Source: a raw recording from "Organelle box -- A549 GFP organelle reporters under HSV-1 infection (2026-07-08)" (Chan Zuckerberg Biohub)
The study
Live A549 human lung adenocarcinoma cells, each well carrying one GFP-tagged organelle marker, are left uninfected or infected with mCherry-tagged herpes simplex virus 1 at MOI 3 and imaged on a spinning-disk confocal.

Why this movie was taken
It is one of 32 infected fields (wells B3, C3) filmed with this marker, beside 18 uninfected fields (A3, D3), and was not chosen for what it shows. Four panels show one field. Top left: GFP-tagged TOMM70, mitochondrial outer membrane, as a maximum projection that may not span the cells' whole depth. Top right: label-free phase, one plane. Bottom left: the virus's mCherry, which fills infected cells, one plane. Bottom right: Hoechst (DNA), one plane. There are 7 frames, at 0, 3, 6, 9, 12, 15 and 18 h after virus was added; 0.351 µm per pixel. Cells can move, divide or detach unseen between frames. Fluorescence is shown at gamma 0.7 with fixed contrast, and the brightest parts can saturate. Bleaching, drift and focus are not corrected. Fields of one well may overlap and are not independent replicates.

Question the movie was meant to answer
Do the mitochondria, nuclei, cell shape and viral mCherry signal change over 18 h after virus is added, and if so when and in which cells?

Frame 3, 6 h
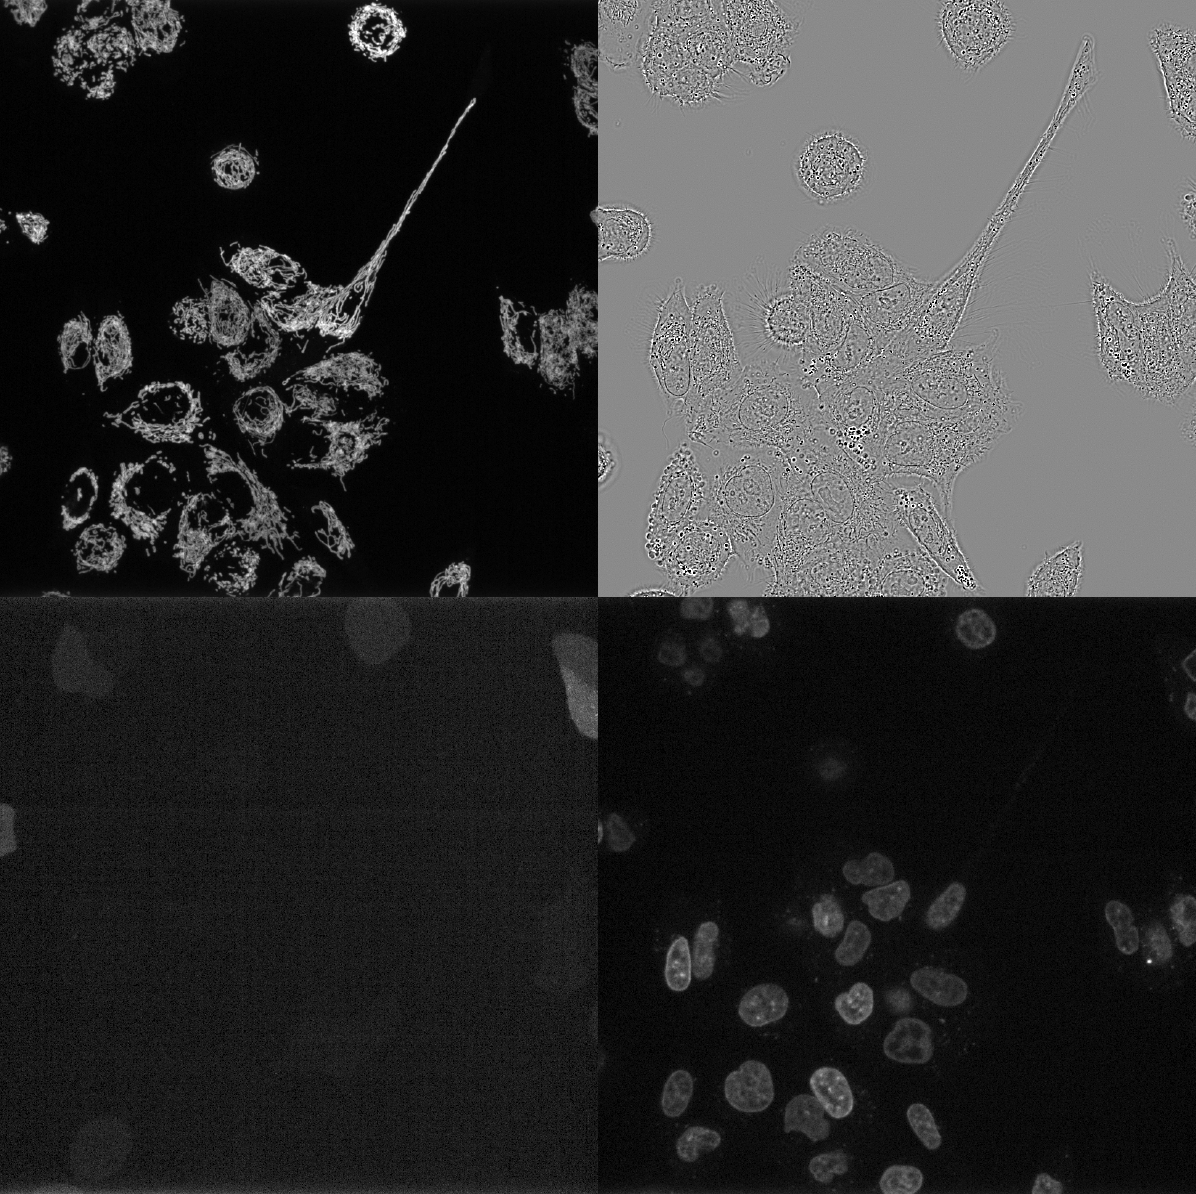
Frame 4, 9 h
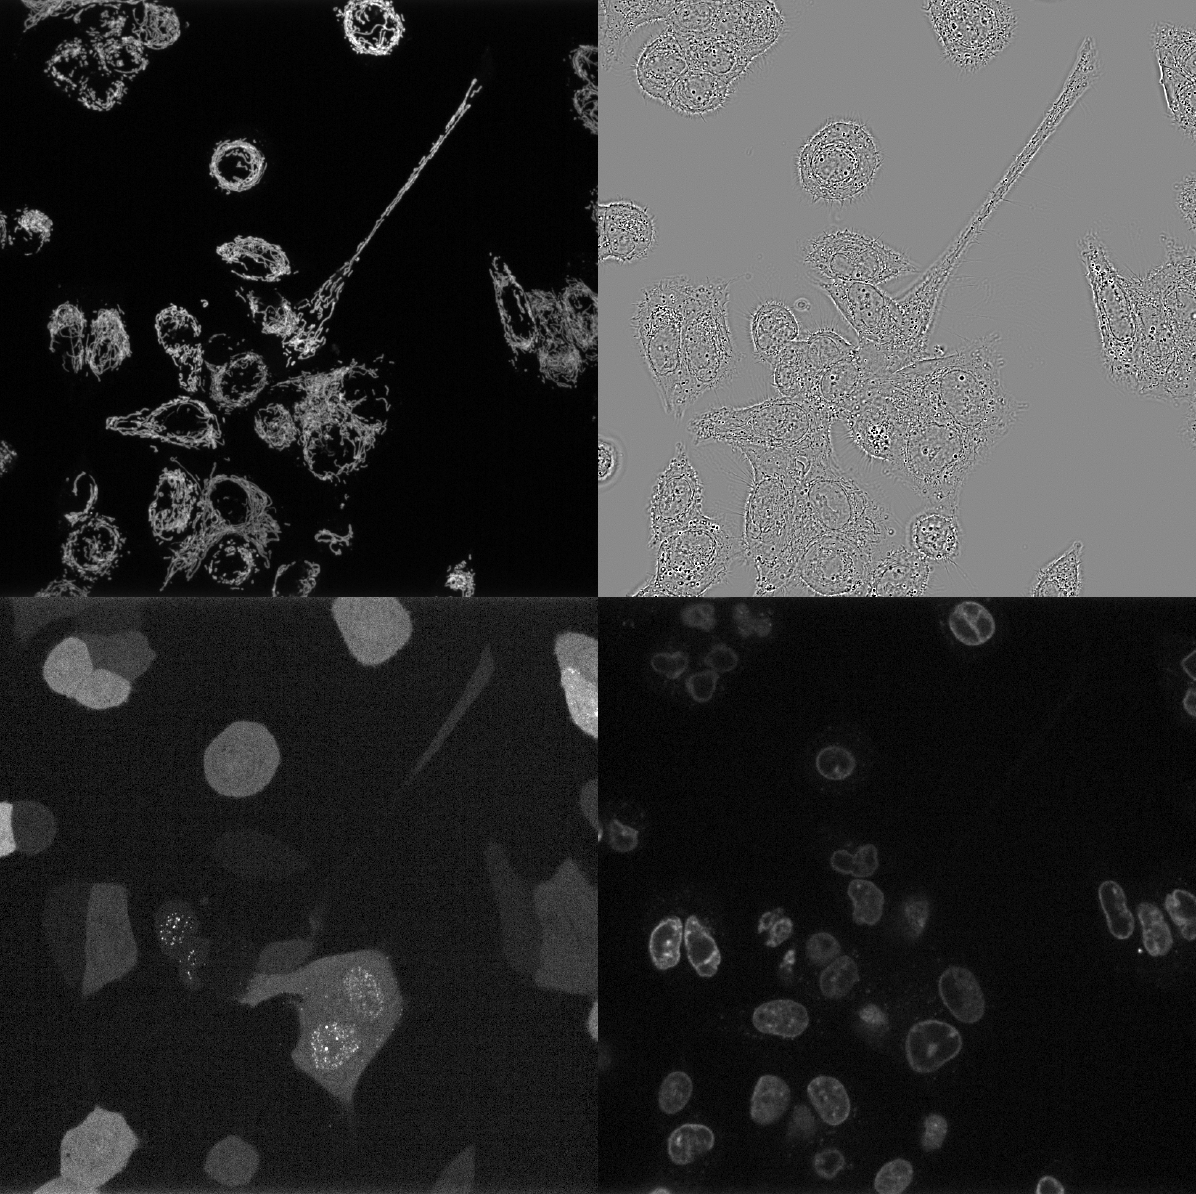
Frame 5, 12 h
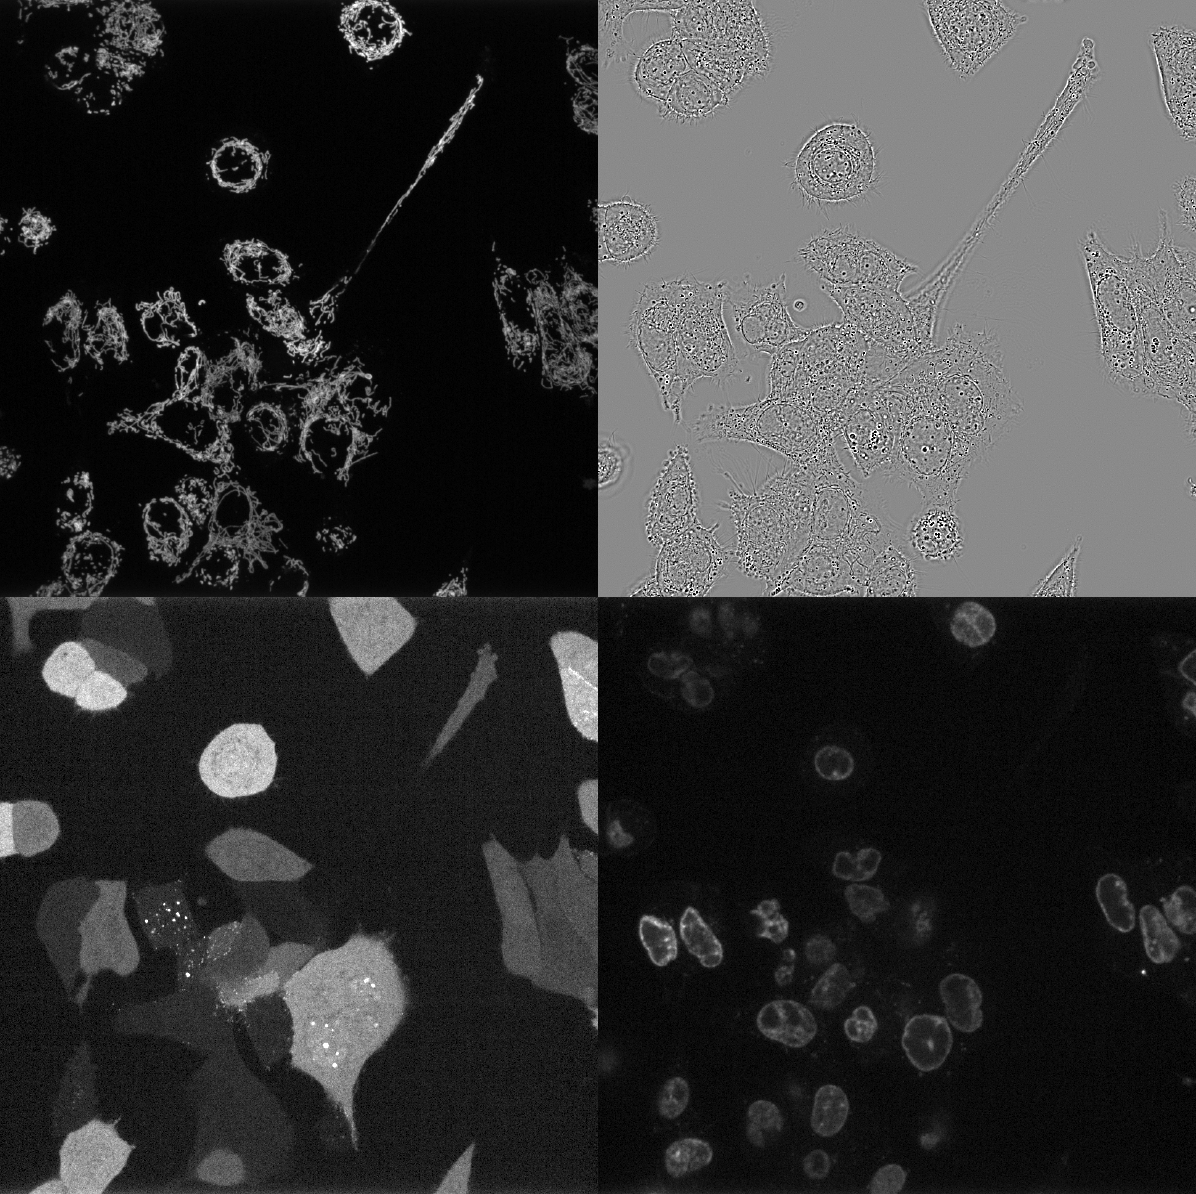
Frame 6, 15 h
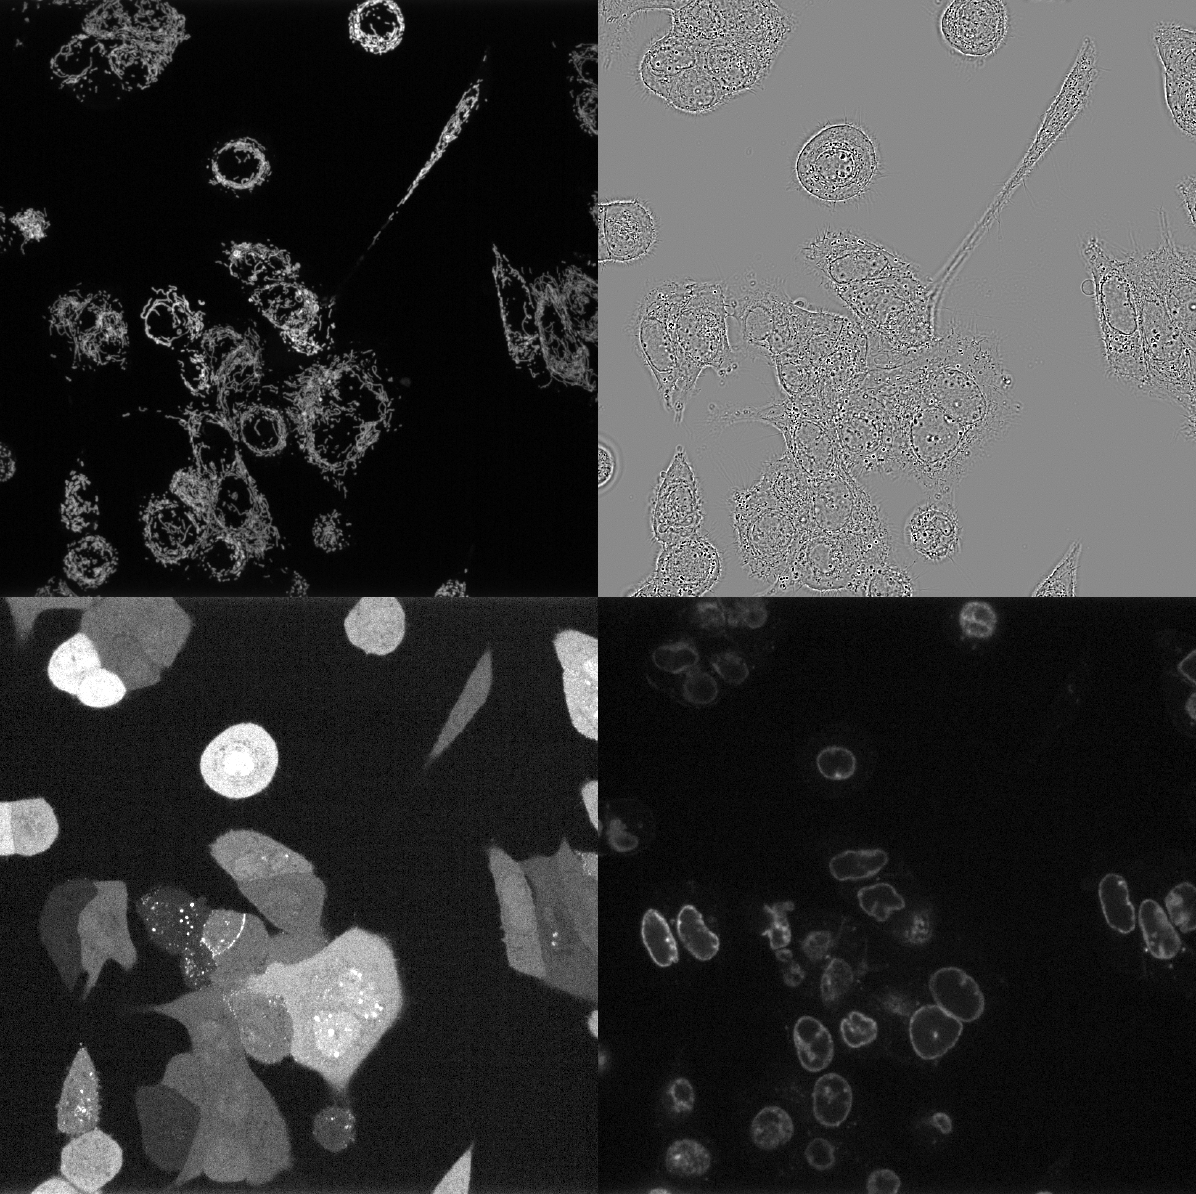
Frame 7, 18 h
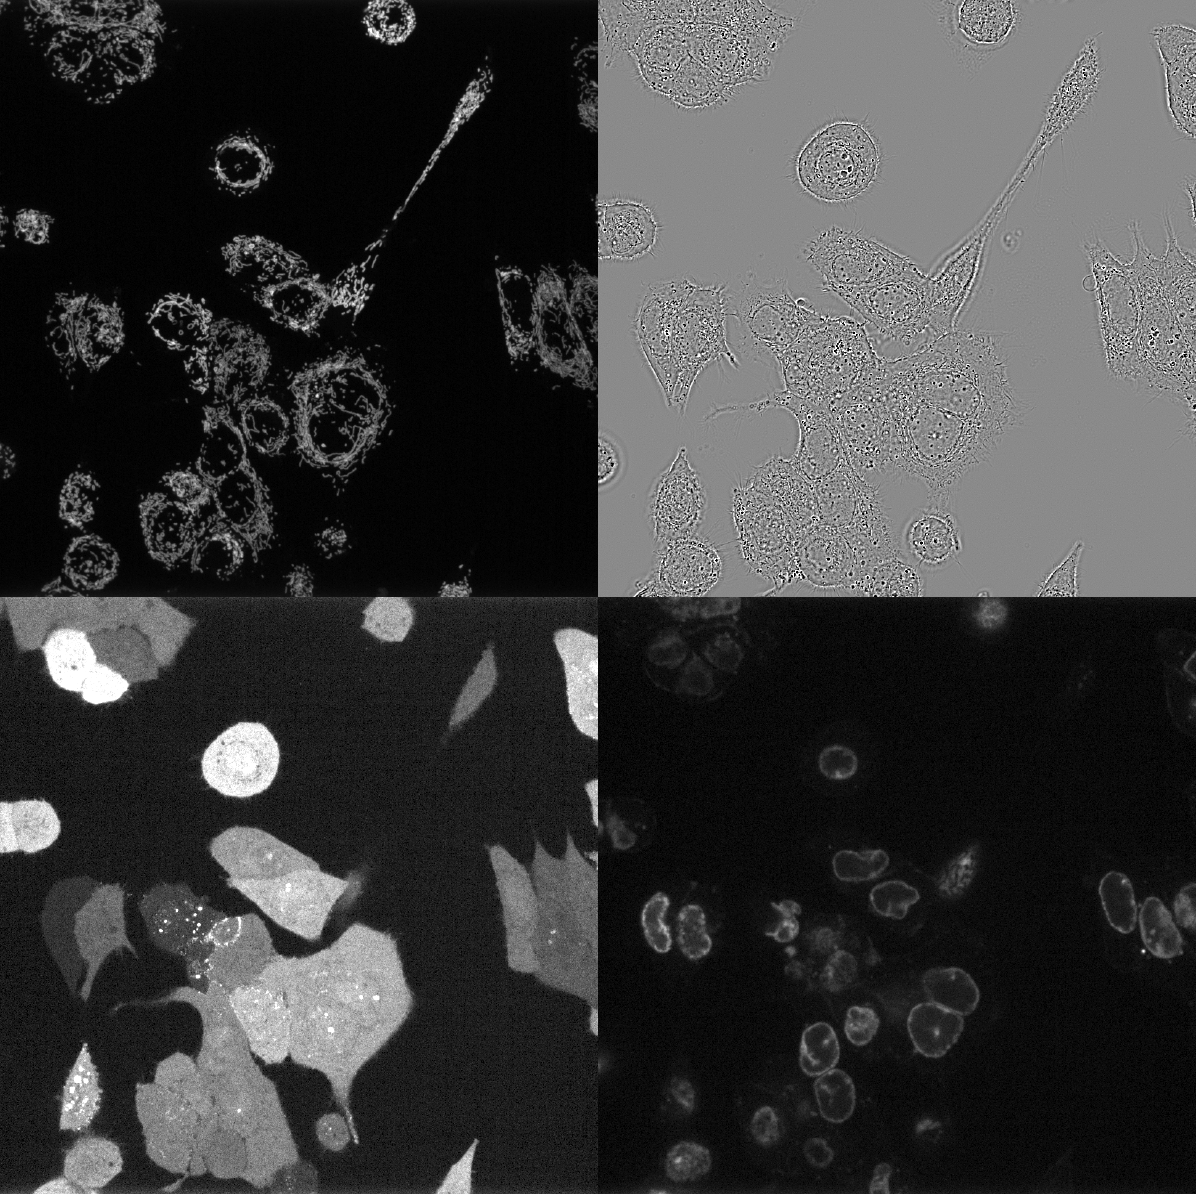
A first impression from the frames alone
Puncta organise into a bright arc along a cell contact, then contract to a small ring. Seen: puncta form a loop around one cell at 12 h, become a nearly continuous bright arc at 15 h, and a smaller ring at 18 h. The 15 h arc separates areas of different mCherry brightness. Known: HSV-1 can direct virions to junctions for cell-to-cell spread. Inference: the structure could be virions gathered at a junction, but also a nuclear-rim accumulation, a cell engulfed by its neighbour, or a closing entotic-like border. The contraction is what needs explaining.

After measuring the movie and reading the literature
Viral signal lines one border between infected cells
In one herpes-infected field, red viral signal formed a bright line along the contact between two infected cells at 15 h and was still there at 18 h around a smaller cell outline, which resembles the known build-up of herpes particles where cells touch but was seen as a continuous line only once.

The tests that would settle the mechanism could not be run: there is no capsid, glycoprotein, junction or lamin marker, no mCherry z-stack, and three hours pass between frames. What follows concerns one cell.

Herpes simplex virus 1 spreads where cells touch, so viral material on a contact is expected. In the main field a small infected cell lies between a dim, puncta-filled cell and a larger infected cell. Scattered red dots mark its outline at 12 h, a narrow bright arc runs along the right-hand contact at 15 h, and a smaller ring is present at 18 h.

The arc is real. It reaches saturation, against 225-400 on its sides, and is about 0.9 µm wide. A detector independent of my tracing marked one strict continuous line in 16 infected frames: this arc. At 15 h enrichment is 2.3 at the right contact, 1.8 at the left and 1.0 at the cell-free edge.

Contact preference is clear only at 15 h. At 12 h the contact (1.7) barely exceeds the free edge (1.5) and background (1.4), and at 18 h the remaining short free edge is as bright as the contacts. So the material may coat the membrane more generally.

The 15 h arc is not a nuclear rim, running from 7 µm outside the Hoechst object to about 2 µm within it. That crossing also fits poorly with a simple cell border, unless the channels were focused at different heights. At 12 and 18 h the ring lies nearer the nucleus and the rim is not excluded.

The contraction is seen but unexplained. The profile grew and then shrank, about 103, 181 and 98 µm²; a second method gave other sizes but the same order. A change of shape, overlap or section height would suffice. Full engulfment is not supported, because the profile still meets open background and the left neighbour.

No continuous arc appeared in the other 3 infected movies. One (field_C_3_6) has weaker beaded borders, as does a second contact in the main field. My detectors miss weaker lines, including the 18 h ring, so this absence is weak evidence. Uninfected fields have no mCherry objects.

The record has no paper. The nearest opened work, PMC10883806, shows HSV-1 particles going from puncta to clusters along cell contacts in other cell types. What is left as new is a near-continuous line and a later smaller outline in one A549 cell: a further case of a known behaviour, not a new one.

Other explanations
1. Nuclear rim, about 0.08: at 12 and 18 h the ring lies near the nucleus. At 15 h, with a cleaned mask, the arc runs from 7 µm outside the Hoechst object to about 2 µm inside it, so it is not the rim. The same measurement is also against my reading: a cell's border should not cross its own nucleus. Hoechst and mCherry planes may differ in height, or the nucleus may lie partly under the neighbour; a channel offset could not be measured.
2. Two cells overlapping so their diffuse signals add, about 0.10: the sides sum to about 600-650, the aligned peak is 925. A folded or ruffled double membrane could still add brightness.
3. Engulfment or entosis, about 0.07: the profile shrinks, but still meets background (11 µm at 15 h, 4 µm at 18 h) and the left neighbour (14 µm at 18 h). One plane cannot exclude it.
4. Debris or lysosomal mCherry, about 0.10: may explain large dots in the dim left cell; fits poorly with a smooth line.
5. Bleed-through, drift or noise, below 0.03: no continuous match in Hoechst or TOMM70, though TOMM70 is bright at some arc points.
Processing: mCherry is a single plane, so a projection did not create the line; display gamma and clipping only limit how bright it reads. Sectioning at a changing height could produce the apparent contraction.

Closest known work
Nearest, opened: PMC10883806 (Bergeman 2024), live imaging of HSV-1 with red capsids and gM-pHluorin. Particles go from a few puncta to distinct clusters along cell-cell contacts over about 2.5 h, by single-particle exocytosis at preferred sites. Same: puncta first, then build-up at contacts. Differs: Vero, rat fibroblasts, Panc-1 and MRC5; known capsid tag; minute-scale frames; patches and protrusions. Left as new: A549 cells, a near-continuous 15 h line, and a smaller outline at 18 h, in one cell. I read its text, not its figures.
PMC8704881 (review), passages read at a check: directed delivery of virions to cell junctions, promoted by gE/gI; same general process.
PMC3416353 and PMC113978: cited there for particle accumulation at membrane sites and junctions; could not be opened.
PMC10907354 (entosis review): search abstract only, not opened.

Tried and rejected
A generic ridge detector picked up bright cells and edges and was not used. The first polar scan locked onto internal dots. The border survey (222 border measurements from 12 frames, the same contacts repeated over time, some false splits) gave the 15 h arc 2.2 against a median of 1.02; four borders scored above 1.8 besides, three inside one puncta-filled cell and one on a bright shard. It did not flag the ring at 12 or 18 h, so it is supporting evidence only. Channel-offset correlation was weak and inconsistent. The first 15 h nucleus mask leaked into a neighbour and was replaced.

